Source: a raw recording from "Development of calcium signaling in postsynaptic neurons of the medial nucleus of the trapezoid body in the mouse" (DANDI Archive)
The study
The authors image calcium in neurons of the medial nucleus of the trapezoid body (MNTB), an auditory brainstem relay driven by the calyx of Held, in slices from mice aged one day to three weeks (hearing onset about day 12). They give receptor agonists or trains of electrical stimuli to ask how calcium signalling through transmitter receptors changes with age.

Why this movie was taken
It is one of many recordings across ages and stimuli, not chosen for what it shows. The mouse is postnatal day 14, sex unknown; stimulation is at 100 Hz, and the session also lists 50 and 10 Hz movies. Widefield GCaMP fluorescence brightens as calcium rises. Left: fluorescence, fixed contrast, no bleaching correction. Right: dF/F against each pixel's running 40 s median after linear detrending (black -3.4%, dark grey none, white +10.2%); slow or sustained changes are suppressed. Paired light and dark edges suggest movement; horizontal bands or uniform shifts may be optical. The 97 frames, about 2 s apart, span 0 to 192.1 s; every second raw frame from 31-223 of 240 is shown, binned 4x4, without motion correction. Stimulus times are not stored; scale is not recorded; orientation may be rotated or mirrored.

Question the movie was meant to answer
Does fluorescence in the MNTB slice change during the recording with 100 Hz stimulation and, if so, when, where and for how long?

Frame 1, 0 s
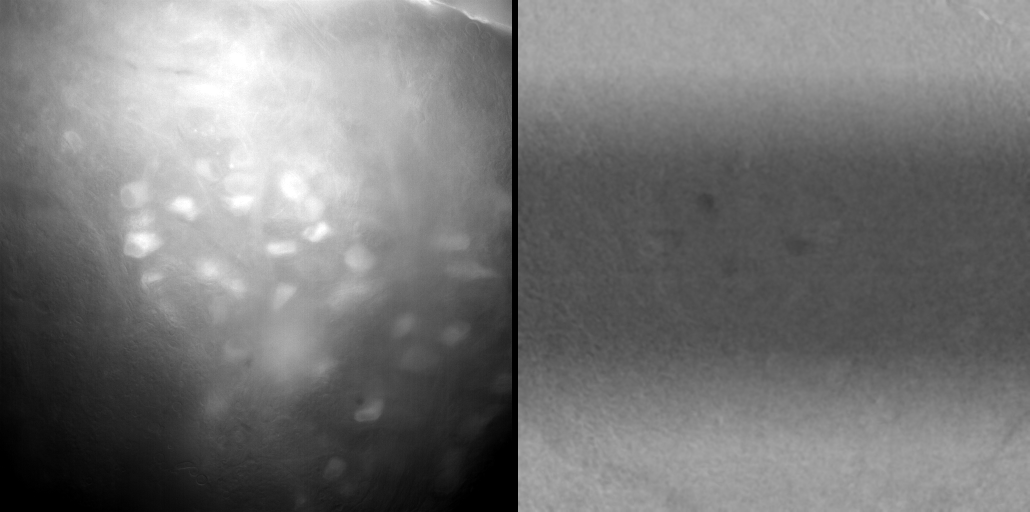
The slice holds principal neurons of the MNTB, seen as a cluster of rounded, GCaMP-bright cell bodies in hazier tissue, where out-of-focus cells and neuropil probably add to the glow. In this nucleus, each principal neuron is typically driven by one giant glutamatergic terminal, the calyx of Held, and sends glycinergic inhibition to other auditory nuclei. Calyceal glutamate opens AMPA and NMDA receptors; the resulting depolarisation and spikes also open voltage-gated calcium channels, while metabotropic receptors can release stored calcium. Pumps, exchangers and buffers then bring calcium down. At postnatal day 14, just after hearing onset, AMPA transmission is known to be fast and NMDA input declining, so the 100 Hz train asks how much calcium still accumulates in the soma.

No neuron stands out as a calcium transient now. At least two bright somata, and more faintly a third, sit slightly below their own running median, so their calcium may rise later, although drift or focus could do the same. Resting brightness varies widely between cells, which may reflect GCaMP expression as much as calcium. The zones on either side of the cluster are about 5% above their running medians while the band holding most of the cluster is within about 1%. The bright zones cross cells and background alike, so they are probably optical rather than network activity.

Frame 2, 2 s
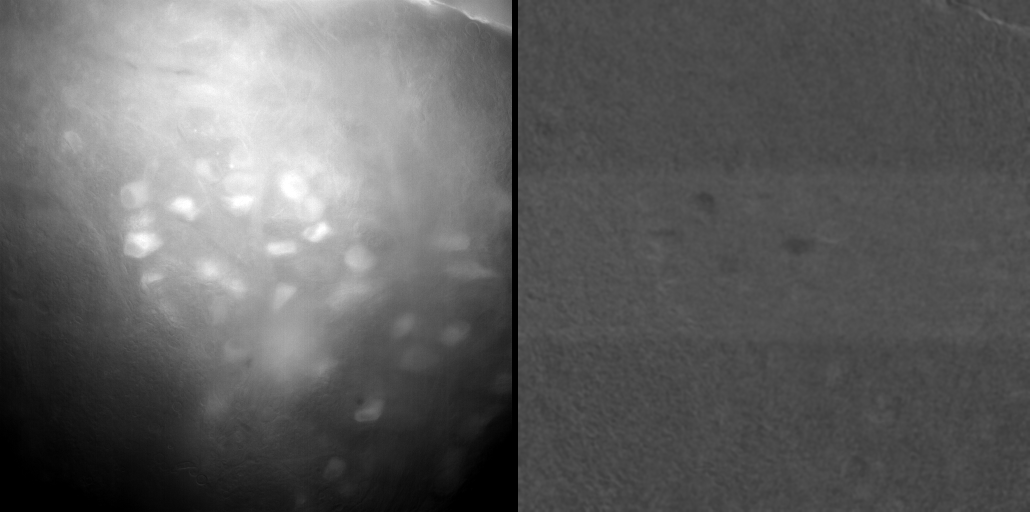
The MNTB neurons remain quiet over these two seconds: no soma brightens, so no calcium transient large enough to show here has begun. The same two bright principal neurons still sit slightly below their own running medians, with the third only barely visible. Because these dips keep to individual somata after the broad brightening on either side of the cluster has gone, they are not part of it. Their calcium may be at a baseline that is exceeded later in the median window, perhaps once the train arrives, but a slow focus change affecting those cells remains possible. A thin pale streak beside one of them looks more like a slight tissue shift than calcium entering a process.

That brightening disappears within one frame, equally across somata, neuropil and background. This strengthens the optical reading, since calcium clearance would follow cell outlines and differ between cells.

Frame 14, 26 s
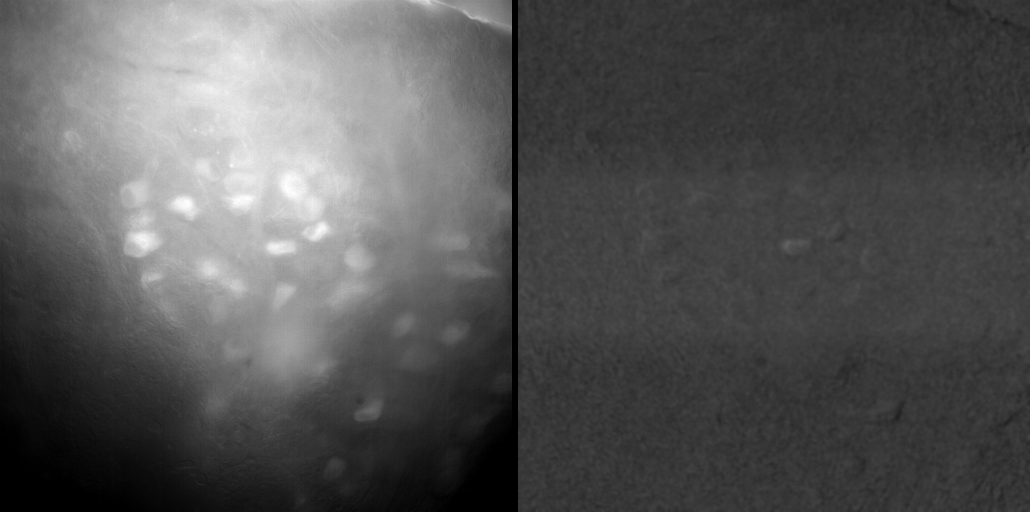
One principal neuron near the middle of the cluster probably undergoes a small, slow rise in calcium, while the population shows no shared transient. Its elongated soma stays below its running median through 14 s, has nearly returned to it by 18 s, and is slightly above it at 26 s. A 100 Hz calyceal train would be expected to load calcium within a second or so, and usually in several neurons together, so this gradual, solitary climb looks more like spontaneous activity, store release or slow recovery than an evoked response. Focus drift remains a real alternative, because the soma first brightens along its rim at 22 s and a neighbour carries a dark edge at 26 s.

The second soma's dip is gone by 10 s, after many cells gained paired edges at 6 s, so tissue movement may explain it. Neither cell provides evidence that the train has arrived.

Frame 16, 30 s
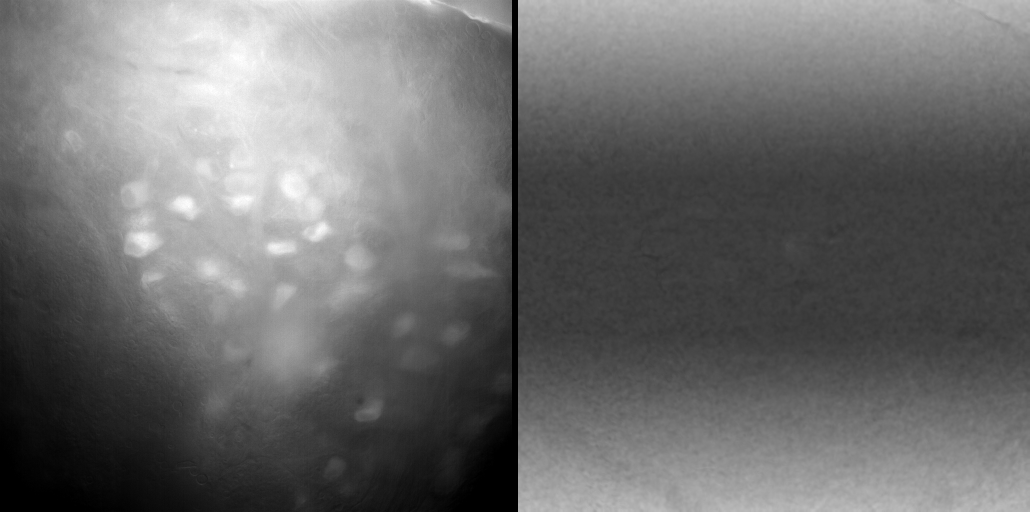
The principal neurons still show no shared calcium rise that would mark a 100 Hz response. The elongated soma near the middle of the cluster has gained about 2% relative to its surroundings since 14 s and largely holds that gain at 28 and 30 s. Its patch in dF/F fades at 30 s, but the cell itself dims by only about 0.2%. The pale rims and dark edges of its neighbours disappear in the same step, so a small return in position or focus explains this fading better than rapid calcium extrusion. A lasting rise in this neuron's calcium or a slow focus change could explain the gain itself; a train response would be expected to involve more cells and to decay.

The large brightening at 30 s is almost certainly not network activity. It fills two smooth bands across the full width, ignores cell outlines, continues past the slice edge and spares the MNTB somata between them. Its similar fractional size in bright and dim tissue suggests a brief change in illumination or exposure, which cannot be used to time the train.

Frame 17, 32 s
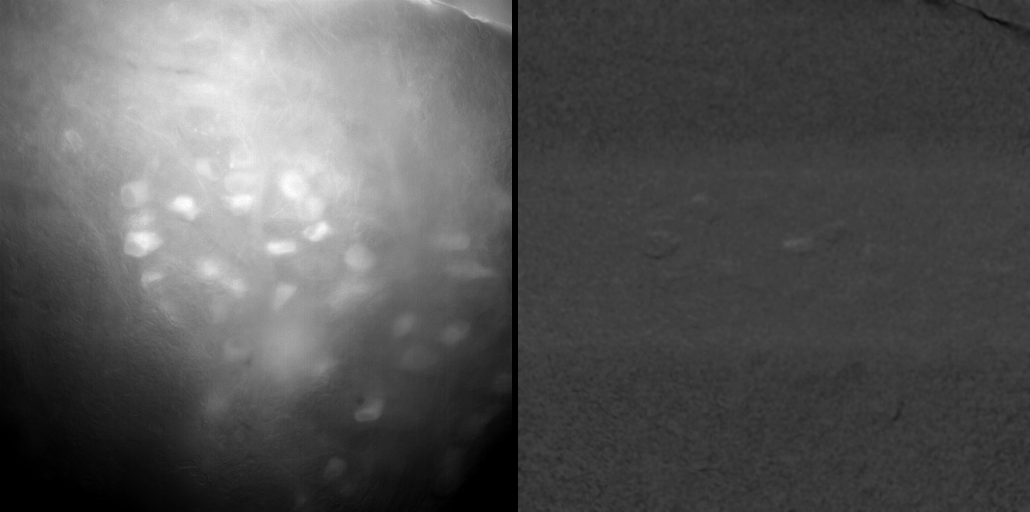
The MNTB principal neurons still show no shared calcium transient: the broad brightening is gone within 2 s and leaves no raised signal in the somata. Had synaptic drive loaded these neurons with calcium, GCaMP unbinding and calcium extrusion would probably have left a fading, cell-shaped signal that differed between neurons, so the one-frame reversal strengthens the illumination or exposure reading.

The elongated soma near the middle of the cluster is again slightly above its running median, and remains about 2% brighter relative to its surroundings than at 14 s. A thin dark edge under a bright neighbour at the cluster's side, a dark streak by an isolated cell farther out, and a sharp dark line along the slice border, where no neuron is firing, show that the whole slice makes small shifts. These shifts can explain the small flicker at 30 s. The gain beneath it is a held step, which a slow focus change or a lasting calcium rise in this one cell could produce. Nothing yet marks the 100 Hz train.

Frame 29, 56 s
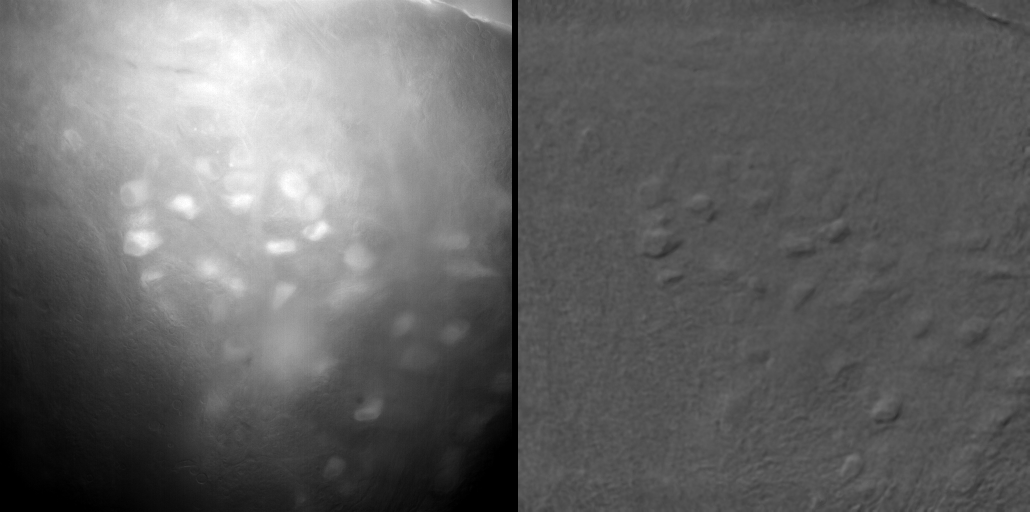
The MNTB principal neurons still show no shared calcium rise. Instead the slice itself moves and carries them along. From 40 s the somata gain paired dark and pale edges, strongest around 48 s and still clear at 52 s; by 56 s the polarity has largely reversed, as if the tissue had shifted back past its usual position. Calcium entering through glutamate receptors or voltage-gated channels should brighten whole somata, to different degrees in different cells. Here, neurons scattered across the field, fine background texture and the slice border all shift together. Perfusion flow or relaxation of the slice could cause this, though the movie does not show which.

During the movement, between 50 and 56 s, the field also brightens by up to about 1.5%, nearly equally in cells, neuropil and distant tissue, so it is probably optical. The elongated soma carries the same edges as its neighbours but keeps most of its earlier gain over its surroundings, so lateral movement does not remove it; focus or lasting calcium remain open. The bands at 36 and 40 s again cross cells and background alike. A weak evoked transient could be hidden beneath this motion, but no large or sustained response is visible.

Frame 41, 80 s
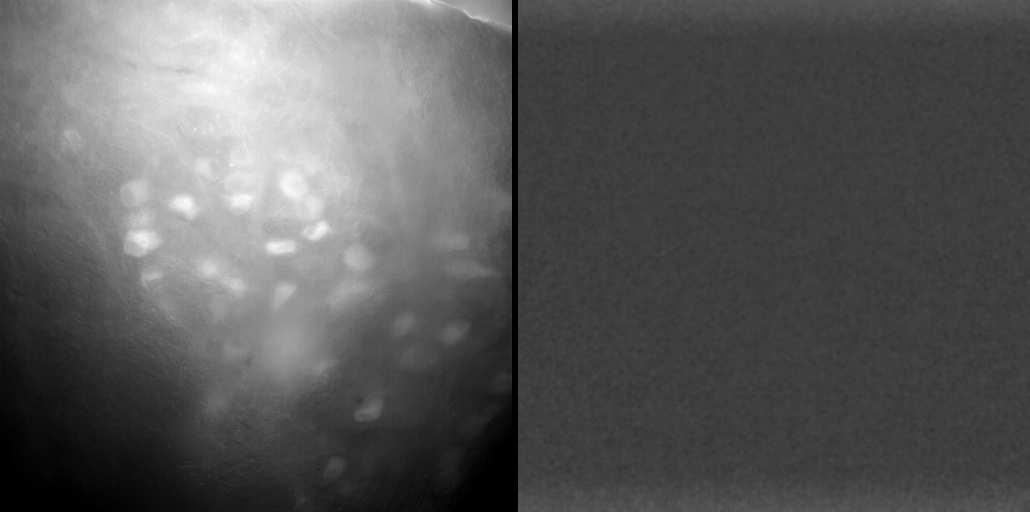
The MNTB neurons stay without a detectable calcium response while the slice settles. The paired edges on the somata weaken by 60 s, linger faintly to about 68 s and are essentially gone by 76 s. They fade across the cluster, as expected if tissue displacement relaxes, whereas calcium clearance should leave whole somata dimming at their own rates.

Two neighbouring somata below the middle of the cluster look slightly darker than their running medians at 60 and 64 s. A small fall in calcium is possible, but the fading motion edges around them make focus or position more likely.

By 80 s the neurons match the flat background, so with little motion left to hide it, a moderate evoked rise lasting several seconds should now be visible. None is, and somatic brightness looks unchanged, which also argues against a large sustained rise. Either the train has not arrived, or it evokes too little or too brief somatic calcium to detect here.

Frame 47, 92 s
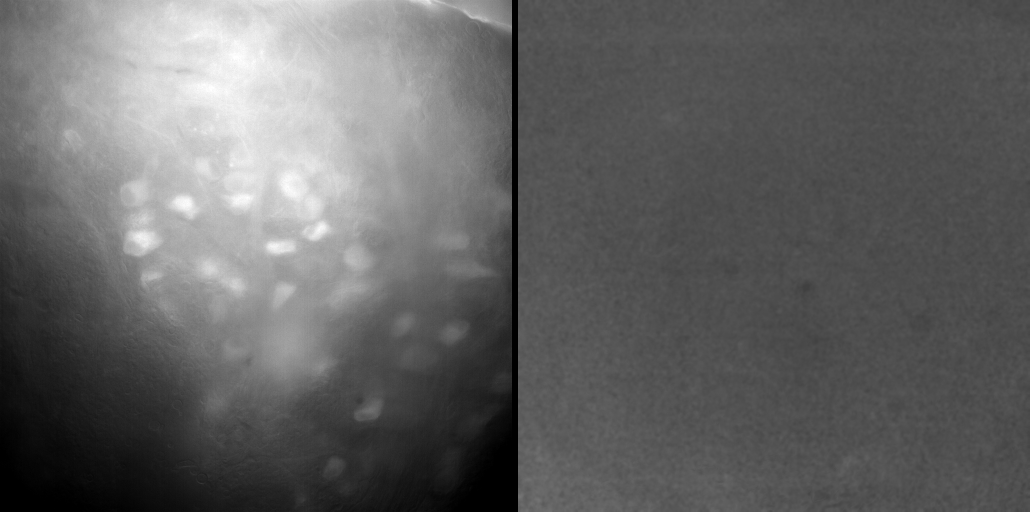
The first change that may belong to a response appears at 92 s, when the slice brightens broadly, by about 0.6-1% over the cluster and up to about 2% in the dimmest tissue far from it. At least one rounded soma at the dim far end rises slightly more than its surroundings. Glutamate released by a train could raise neuropil calcium and begin to load such cells, although most of this broad light does not follow cells and may be optical. Timing favours stimulation: other recordings in this dataset, from other mice, ages and frequencies, also begin to brighten at about 92 s. A stimulus-linked optical effect would share that timing, so synaptic origin is not established.

From 90 s the wedge-shaped soma below the middle of the cluster and another toward its side fall slightly below their running medians; at 92 s they remain dark, joined faintly by a third. These patches carry no clear paired edges. The wedge-shaped soma does not actually dim relative to its surroundings, so its dip probably comes from the running median rather than from falling calcium.

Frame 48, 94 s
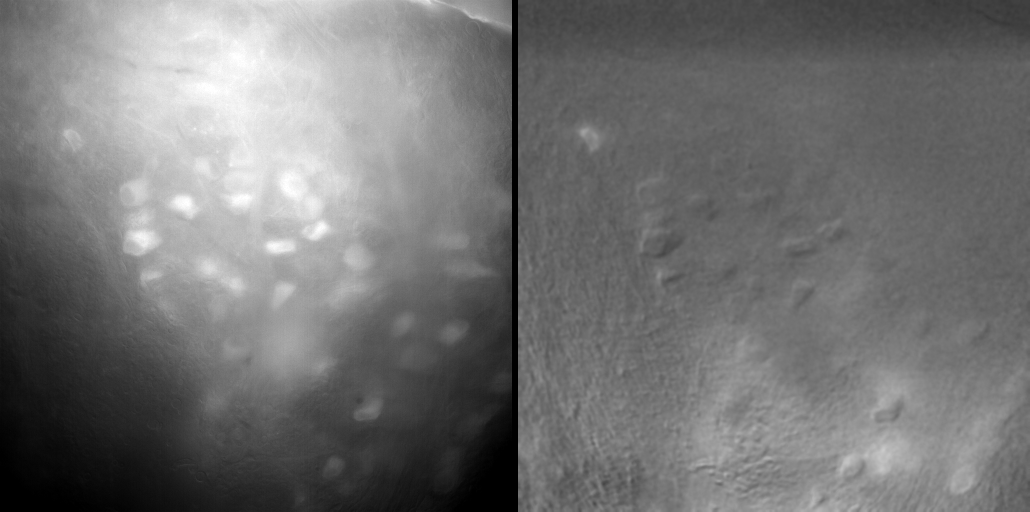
Several neurons outside the main cluster now show the first credible cell-shaped calcium rise of the recording. The isolated cell beyond the cluster's side brightens across its soma within 2 s, by about 3.6% against 1.8% in the tissue around it. On the opposite, dimmer side, at least two rounded somata and a hazy patch beside them rise well above their running medians, by roughly 4-6%. A stimulated axon bundle could do this by releasing glutamate, depolarising cells and opening calcium channels, while out-of-focus cells or neuropil would supply the haze. The train has plausibly arrived: other recordings of this dataset, across mice, ages and frequencies, are also brightening at 92-94 s, although no stimulus marker confirms it.

The slice also shifts in the same frame: the bright cluster somata carry paired edges and the background texture ripples. Movement or refocusing could therefore contribute, although the isolated cell brightens without paired edges of its own. Distant tissue brightens by about 2%, and the bright cluster somata rise by much the same amount, so they show no clear whole-soma response of their own. Their inputs may not have been recruited, or high resting fluorescence may mask a small rise.

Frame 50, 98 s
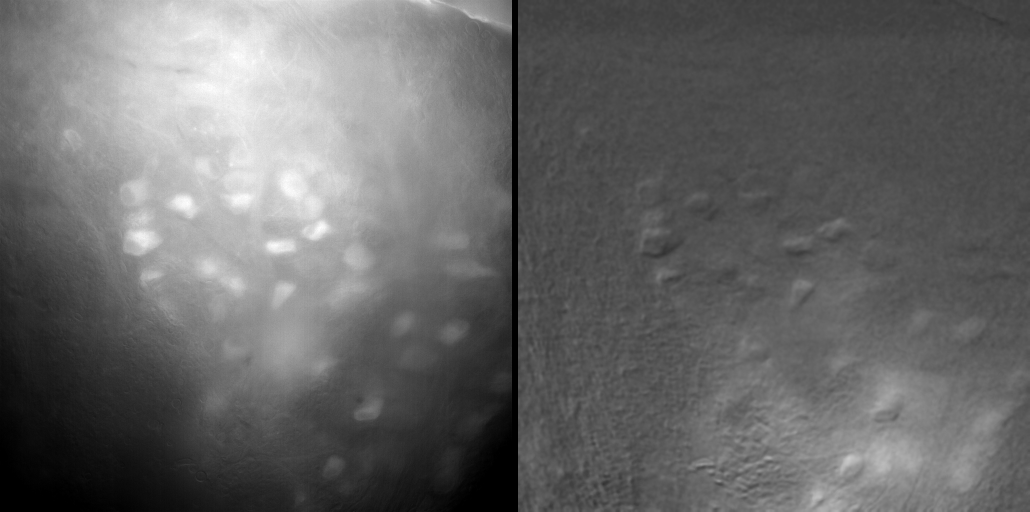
The neurons and neuropil on the dimmer side reach their strongest calcium-like signal at 96 s, when somata and haze there rise by about 7-10%, and are already falling at 98 s. The signal also reaches the half of the cluster nearest them: at 96 s this tissue gains about 4-6%, against about 2% in distant tissue. Cluster somata rise no more than the haze over most of this region, so neuropil or out-of-focus cells could carry it. At 98 s the somata and patches on the dimmer side still stand out by about 3-6%, while distant tissue is back within about 0.6%. Release onto many cells could produce this regional, graded pattern; in MNTB, non-calyceal inputs also give a steady depolarising drive during prolonged high-frequency activity [PMC13197447].

The isolated cell does not share this time course: its signal is largely gone by 96 s, when the slice is displaced most. Movement alone should have been worse then, so a brief calcium transient is the better reading, although a passing refocus remains possible. Strong paired edges at 96 s and the uniform part of the brightening make the size of the peak uncertain, especially over bright somata.

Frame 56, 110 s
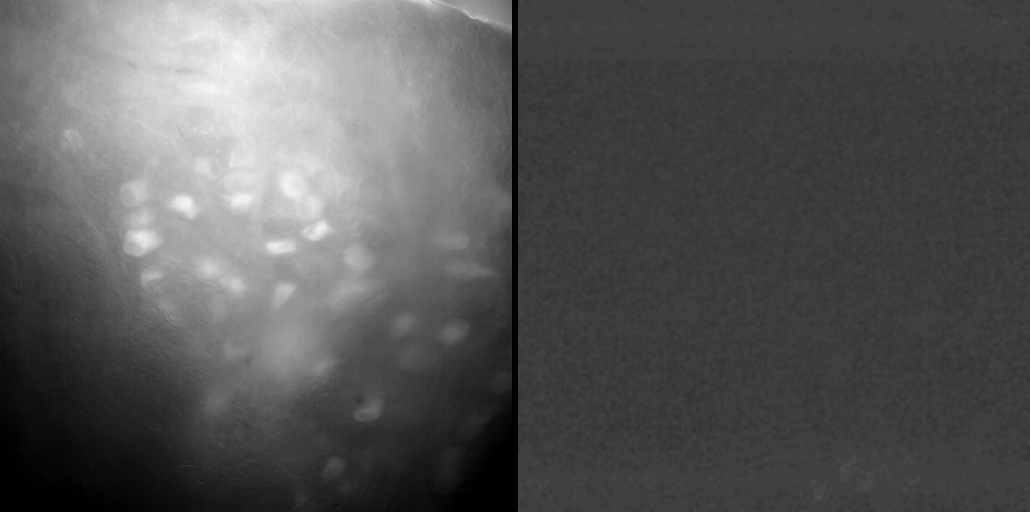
The neurons and neuropil on the dimmer side are returning to baseline, as expected if calcium entry has stopped and clearance is under way; MNTB neurons and their calyces carry the plasma membrane pump PMCA2 [PMC5304411]. The haze has lost about half of its 96 s signal by 98 s, most of it by 100-102 s, and is almost gone by 106 s, while several somata stay above the haze around them and remain faintly raised to about 106-108 s. Slower clearance from cell bodies than from thin neuropil processes could explain the difference, as could the haze being a blurred sum of many cells. One of the two neurons nearer the cluster fades gradually. The other and the wedge-shaped soma keep most of their extra brightness over their surroundings at 110 s, which could be slow calcium recovery or a small lasting change of focus.

This decay over several seconds, graded between cells, fits a calcium transient better than illumination flicker, and puts the episode at roughly 92-108 s. However, the motion edges on cluster somata relax over the same period, so displacement may contribute. The running median could also conceal a small lasting elevation at 110 s.

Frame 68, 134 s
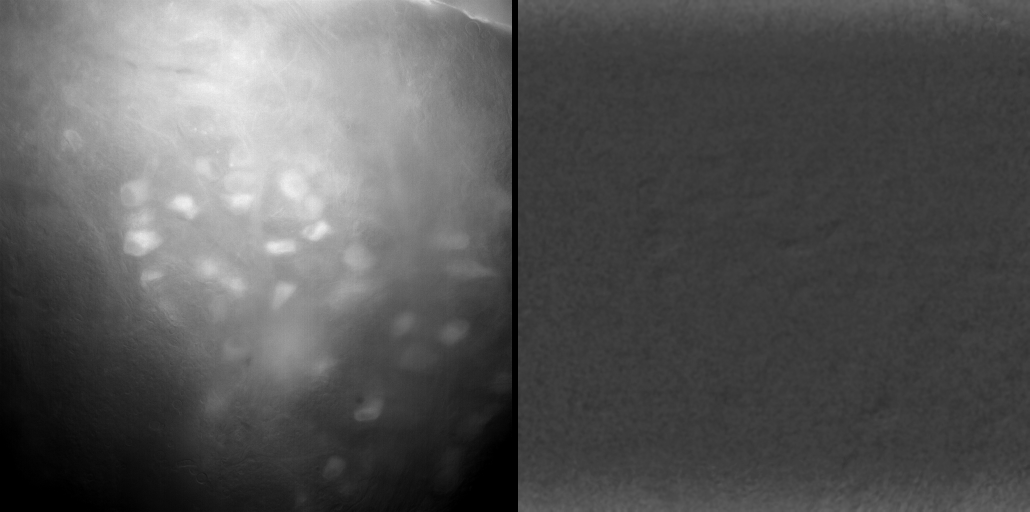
The MNTB neurons are back at rest, and no second calcium rise follows in this interval. The last trace is at 110 s, when the rounded soma and its small neighbour at the dim far end of the slice are still faintly mottled above their running medians. By 118 s, neither stands out. If that residue is calcium rather than slight displacement, clearance in these cells outlasted the 108 s end I gave.

Somatic fluorescence looks the same at 134 s as at 110 s, so no large lasting calcium load is apparent, although a small one could be hidden. A single episode with recovery fits one train followed by pump and exchanger clearance, but the missing stimulus time leaves this unproven.

At 126 s and again at 134 s, cluster somata carry faint paired edges, consistent with slight tissue movement. The bands at 114, 130 and 134 s ignore cell outlines and are probably optical.

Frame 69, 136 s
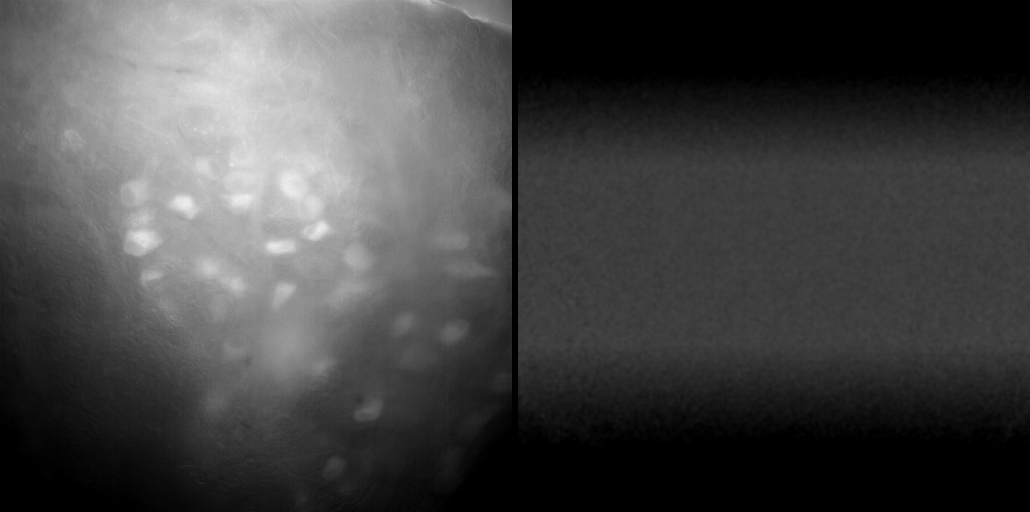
The MNTB neurons stay at rest. In the middle of the field, which holds almost the whole main cluster, no soma departs from its running median, and the faint paired edges seen at 134 s are gone, so the slice has probably settled back slightly.

The large darkening on either side is very unlikely to be falling calcium. It appears within 2 s, spans the full width, continues past the slice border and takes in somata, neuropil and background without following any cell outline. Pumps and exchangers would lower calcium cell by cell, and resting cells have little to lose. It also has nearly the layout of the 30 s brightening with opposite sign, which strengthens the reading of uneven illumination or exposure within a frame.

The isolated cell and the outermost neurons on the dim side lie within the dark zones, so a small response there could be hidden in this frame. Nothing here suggests a second train response.

